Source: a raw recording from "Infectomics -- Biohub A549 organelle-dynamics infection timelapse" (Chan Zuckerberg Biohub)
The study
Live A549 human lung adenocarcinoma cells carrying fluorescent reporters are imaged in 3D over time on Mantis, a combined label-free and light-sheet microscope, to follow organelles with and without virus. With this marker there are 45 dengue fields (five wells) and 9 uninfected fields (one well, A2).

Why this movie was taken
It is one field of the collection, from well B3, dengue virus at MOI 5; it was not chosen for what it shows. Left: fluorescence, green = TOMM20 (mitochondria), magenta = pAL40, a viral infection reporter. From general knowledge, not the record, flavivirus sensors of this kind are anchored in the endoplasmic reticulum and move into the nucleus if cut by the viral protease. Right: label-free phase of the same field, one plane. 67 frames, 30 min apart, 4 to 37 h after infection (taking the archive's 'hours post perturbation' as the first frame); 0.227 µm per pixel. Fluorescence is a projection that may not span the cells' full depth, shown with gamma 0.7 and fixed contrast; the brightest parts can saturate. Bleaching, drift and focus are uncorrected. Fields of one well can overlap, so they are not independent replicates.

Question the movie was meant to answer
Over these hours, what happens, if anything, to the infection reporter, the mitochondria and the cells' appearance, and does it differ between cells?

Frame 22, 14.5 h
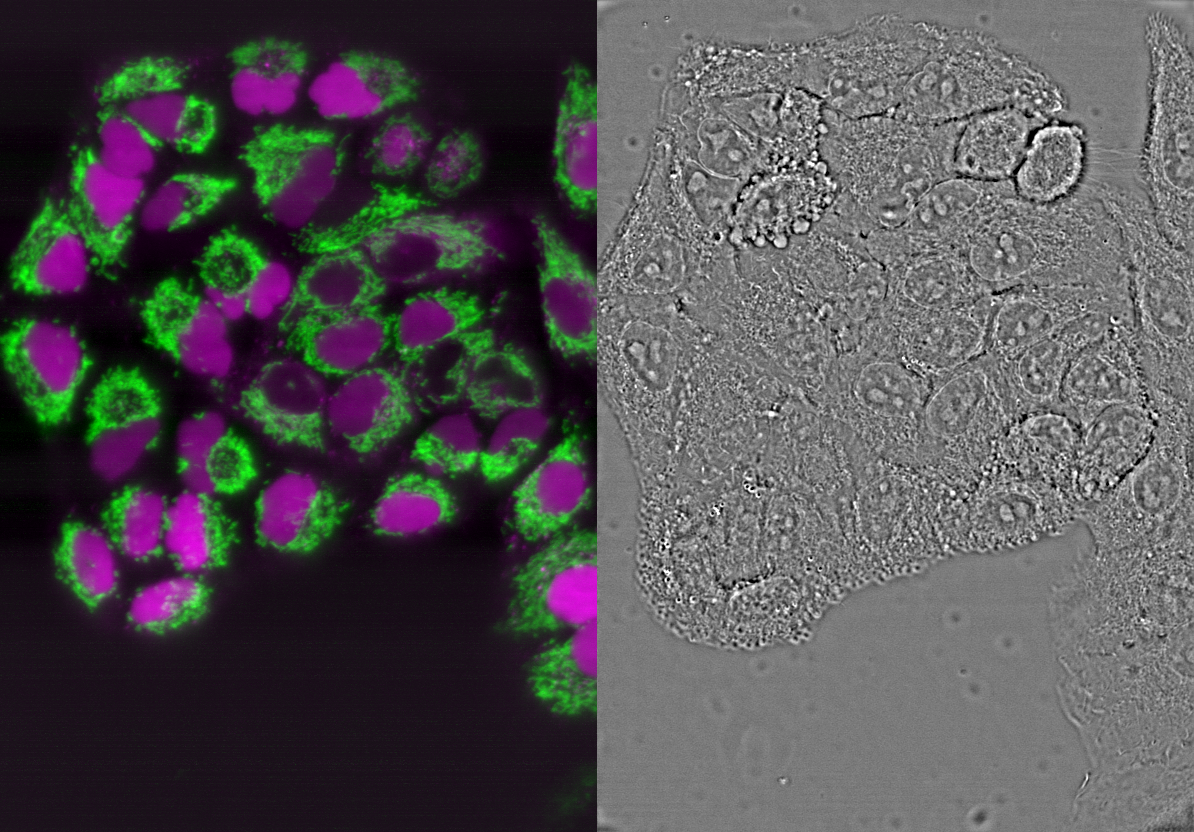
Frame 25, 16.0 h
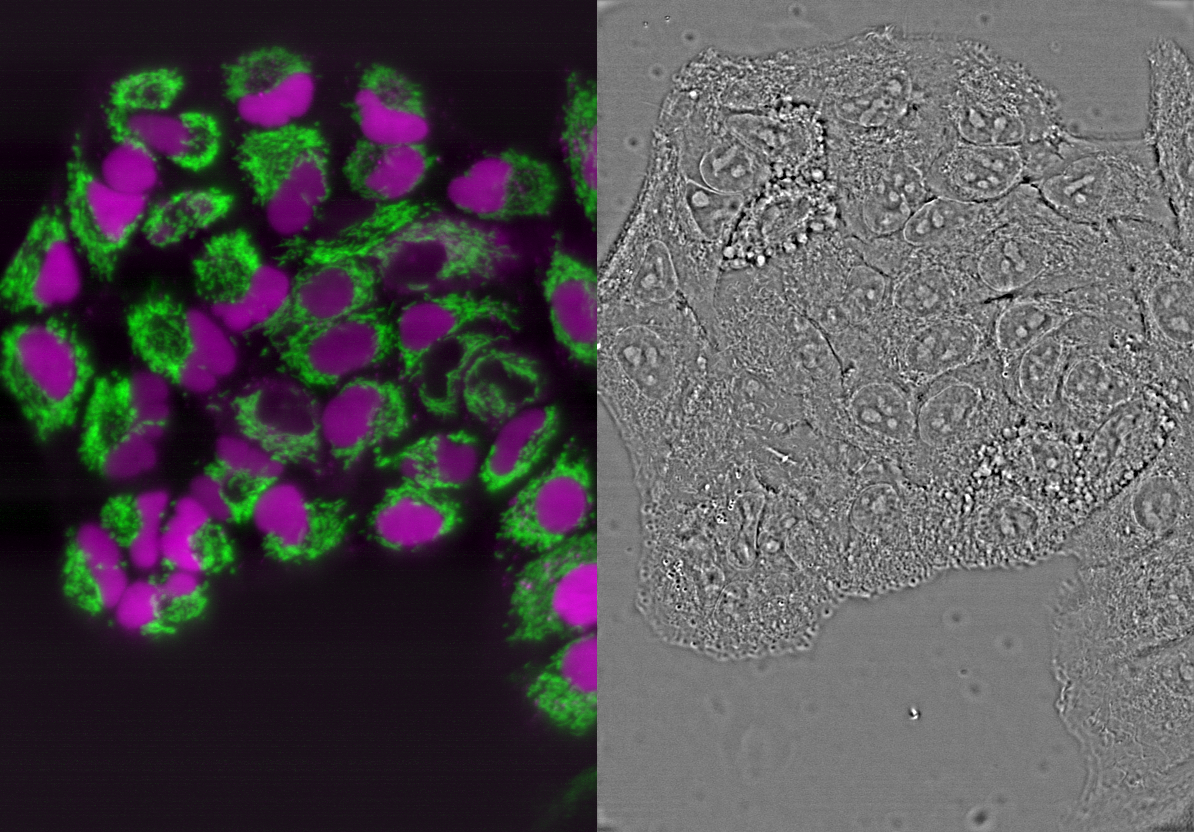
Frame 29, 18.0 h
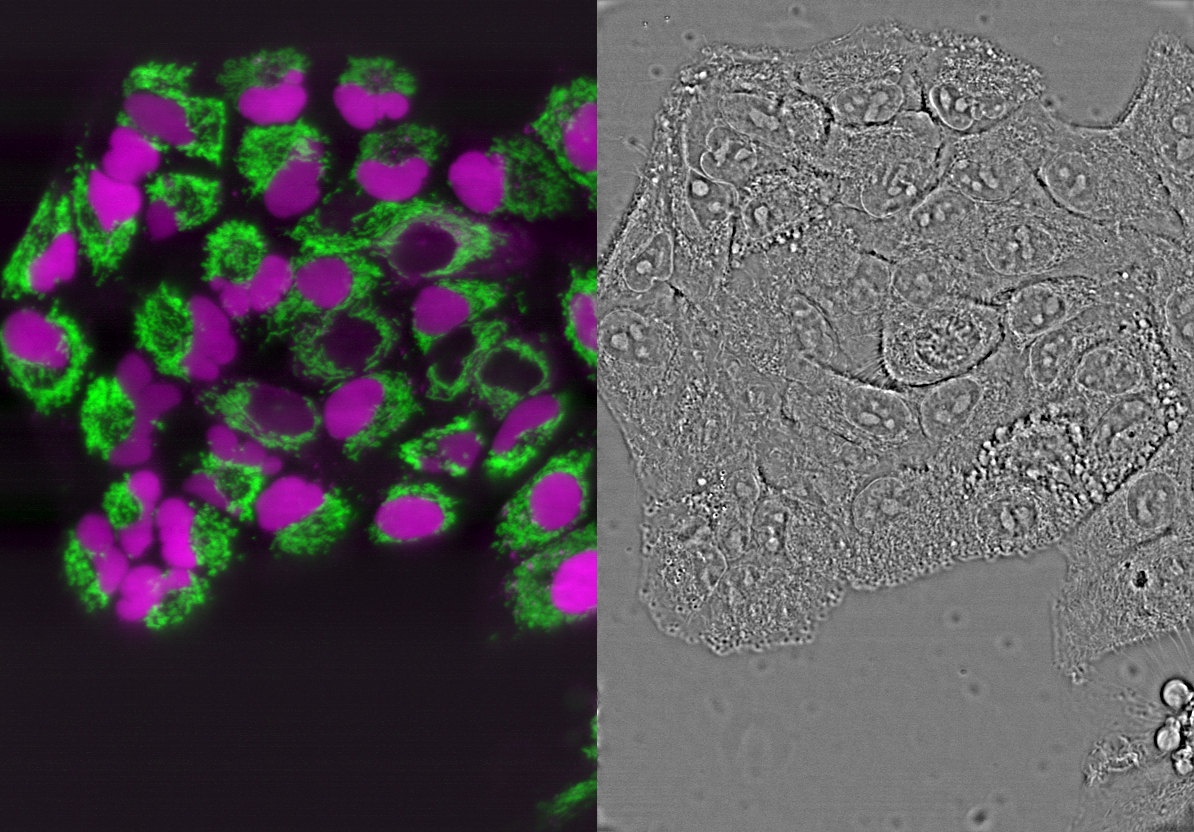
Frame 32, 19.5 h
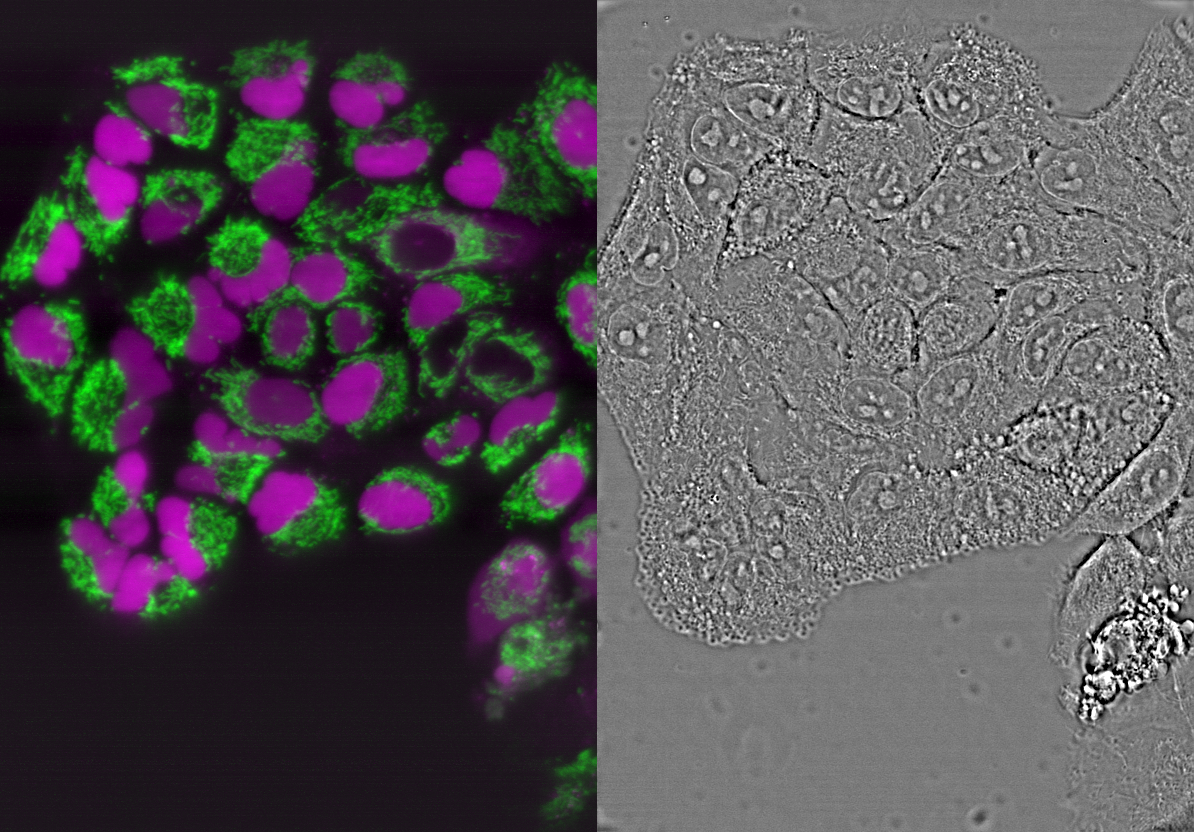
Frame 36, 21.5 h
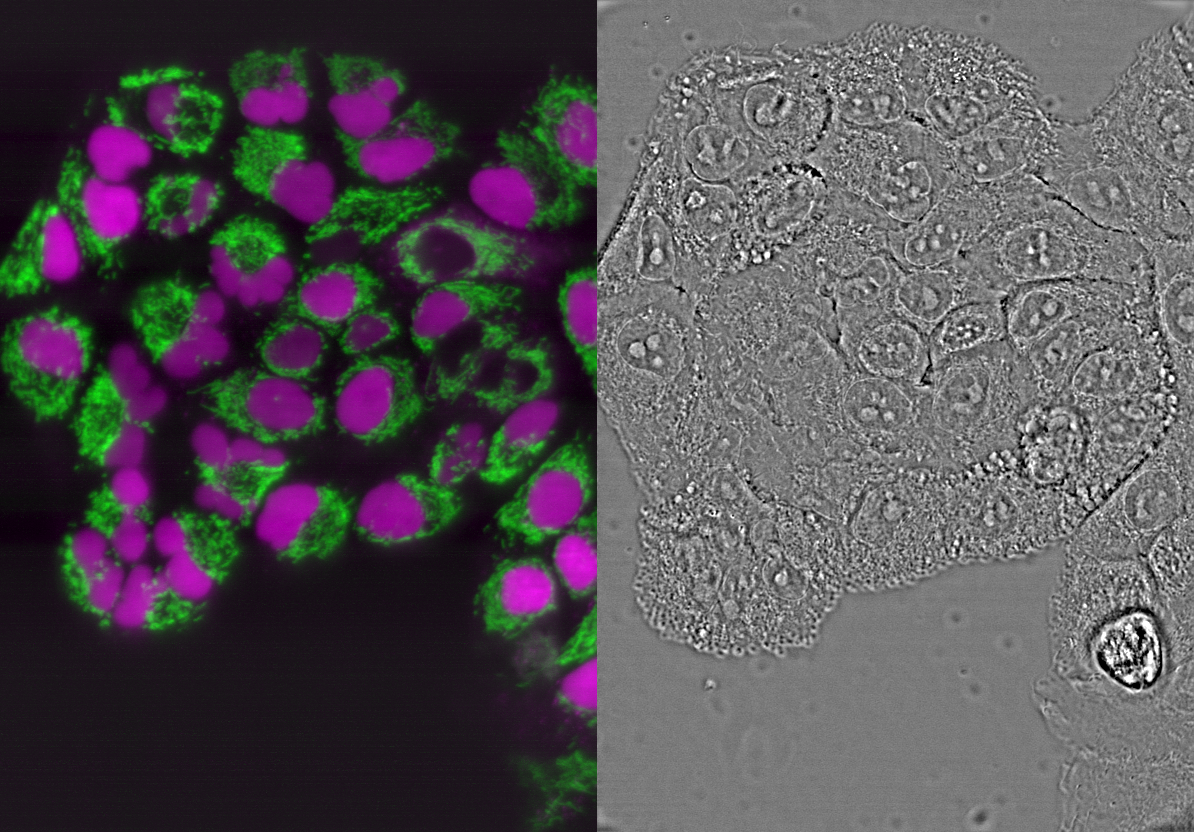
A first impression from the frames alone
Mitochondria form a long-lived, sharply bounded ball or shell beside a lobed nucleus. Seen: from about 14.5 h TOMM20 gathers in a round mass that lasts almost 19 h. By 28.5-32 h it has a smooth circular outline with a brighter rim and a paler meshed interior, and the nucleus folds around it. An ordinary perinuclear cluster would usually have ragged edges. Inference: the mitochondria could coat a spherical body, such as convoluted ER or viral membrane, an aggresome-like inclusion or a large vacuole, or sit in a centrosome-centred cage. The nucleus would then be indented by whatever lies inside. Dengue convoluted membranes are known, but a cell-scale mitochondrial shell is not explained by the background.

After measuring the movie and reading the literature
Mitochondrial ball stops rearranging before cell breaks up
In one dengue-exposed lung cell, a round cluster of mitochondria rearranged for about 12 hours, became smooth-edged during a brief bout of watery vacuoles, then stayed almost rigid for about 4.5 hours before the cell collapsed; eight other dengue-exposed cells followed also became rigid, though only four of the eight rigid cells inspected broke up during filming.

What cannot be tested here comes first: there is no z-stack, viability dye, ER or centrosome marker, and the controls share one well. Cause and mechanism therefore stay open.

After division at about 13.5 h, both daughters gather their mitochondria in a one-sided mass beside a lobed nucleus. The first reader correctly saw one mass last about 18 h and become a smooth ball. It passes through two states.

For 12 h it is a ragged cluster whose fine pattern changes between frames (matching 0.33-0.57 after shift and rotation). An uninfected cell keeps a similar cluster through frames 10-65, also rearranging (0.29-0.63), and at times as round and nearly as rim-bright. The loose ball needs neither virus nor enclosed body.

At 26-28 h watery vacuoles appear around the ball; they resolve by frame 53-54. The edge narrows to 0.68 and then 0.57 µm, and about an hour later matching reaches 0.86, then mostly 0.92-0.96. Across 2.5 h it is 0.89 once a 16-degree turn is allowed: the mitochondria stop moving relative to one another. Phase texture inside is less fixed (0.35-0.64), so the whole content is not shown to be frozen. The nuclear reporter halves and the cell collapses at 33-34 h. The sister becomes rigid from about 30 h and breaks up at 35.5 h.

Nine dengue-exposed cells in three fields were followed and became rigid; seven were picked by the detector, so no frequency follows. A fourth field, other2, shows only a late map signal. In matched late maps, 6 of 8 from dengue fields and 0 of 8 from uninfected fields contain a large rigid patch; brief small patches occur in both. Of eight cells inspected in phase, three had clear vacuoles, three only dark gaps, two neither; four broke up, four did not, and one partly regained motion. The smooth outline was distinct in one cell only. A dip in matching near frame 46 in most movies, controls included, leaves an outside disturbance possible.

A projection can blur shell and solid, and flattening could sharpen an edge. It is unlikely to make moving mitochondria match for hours, although dim movers could hide beneath bright static ones. The files are also reduced in size and sampled every 30 min.

The best reading is an ordinary cluster compacted and stilled in an injured cell. A coat on viral membrane is not excluded. The nearest opened paper, PMC8835529, already links one-sided mitochondrial clustering to tumour-cell death. What is left is the hours-long rigid phase in dengue-exposed cells, not found in six searches.

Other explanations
1. Mitochondria coat a viral-membrane (convoluted ER) body: about 12%. For: flaviviruses gather ER beside the nucleus (PMC10754076); phase shows a round granular body. Against: mesh fills the projected interior; sharp outline appears within about 2 h of vacuolation; loose balls occur uninfected. Not excluded without an ER marker.
2. Large vacuole: under 5% (granular interior). Aggresome or vimentin cage: about 10%, untestable here.
3. Rigidity is real but reversible (low ATP, quiescence), not commitment to death: about 25%. For: 4 of 8 did not break up, one partly regained motion, phase texture is not fully frozen. Against: the ball, sister, C and one other4 cell broke up.
4. Non-viral cause (light dose, medium or stage disturbance, well effect): about 20%. For: pattern matching dips near frame 46 in main, other3, other4 and both uninfected fields, close to the ball's onset; only one control well. Against: other onsets spread over about frames 45-60 and uninfected fields do not become rigid.
5. Artefact of imaging or projection: about 5%. No repeated frames; whole-field sharpness steady; matching is normalised for brightness. Rounding or a depth change could alter edge and rim in a projection.
Probabilities overlap for 3 and 4 with the best explanation.

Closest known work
Nearest opened: PMC8835529 (passages read). Plasma-treated medium gives death-associated, one-sided perinuclear mitochondrial clustering in tumour cells, microtubule-dependent. Same: one-sided cluster in dying tumour cells. Differs: oxidant not virus, fragmentation first, within about 90 min to 2 h. Left as new: the cluster staying rigid for hours after a brief vacuolation, in dengue-exposed cells; not mentioned in the passages read.
PMC10754076 (passages read): Zika ER replication compartments converge beside the nucleus. Same: perinuclear body with flavivirus. Differs: ER, not mitochondria.
Not opened, abstract only: PMC6598784, RSV draws mitochondria to the microtubule-organising centre with lost membrane potential; PMC9555206, Zika vacuoles as a paraptosis signature in neural progenitors; PMC11581322, transient vacuoles after BK polyomavirus entry. Halted mitochondrial movement in injured cells may well be in print; one search on it returned nothing on point.

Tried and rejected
Rejected: repeated frames; field-wide focus shift; loose balls being absent from uninfected cells.
Control check: widening the allowed shift from 7 to 12 px left uninfected late maps at 0-0.0001 of mitochondrial area above 0.85, against 0.0012-0.0852 in dengue. Two dengue maps (other2 and other4, frame 57) also had no large patch.
Against the detector: small single-time patches above 0.85 also occur in uninfected fields (other6 frame 6; other7 frames 6 and 30, up to 23 samples) and early in the main movie (frames 4 and 14). Only persistence separates the late cells. Main E had a high starting value (0.76-0.85), and main A 0.69-0.79, so their change is smaller; E was not inspected in phase.
Field-wide dark-pixel count is not a vacuole measure: it rises to 658 in one control field.
Metrics with faults: thresholded circularity fell late because the paler core dropped out; the centre in a check drifted by up to about 10 px, so roundness and rim values are approximate.
Not done, calls and movie openings being used up: blind count of balls, denominators per field, remaining two control movies, counts of vacuolated cells that stay mobile.

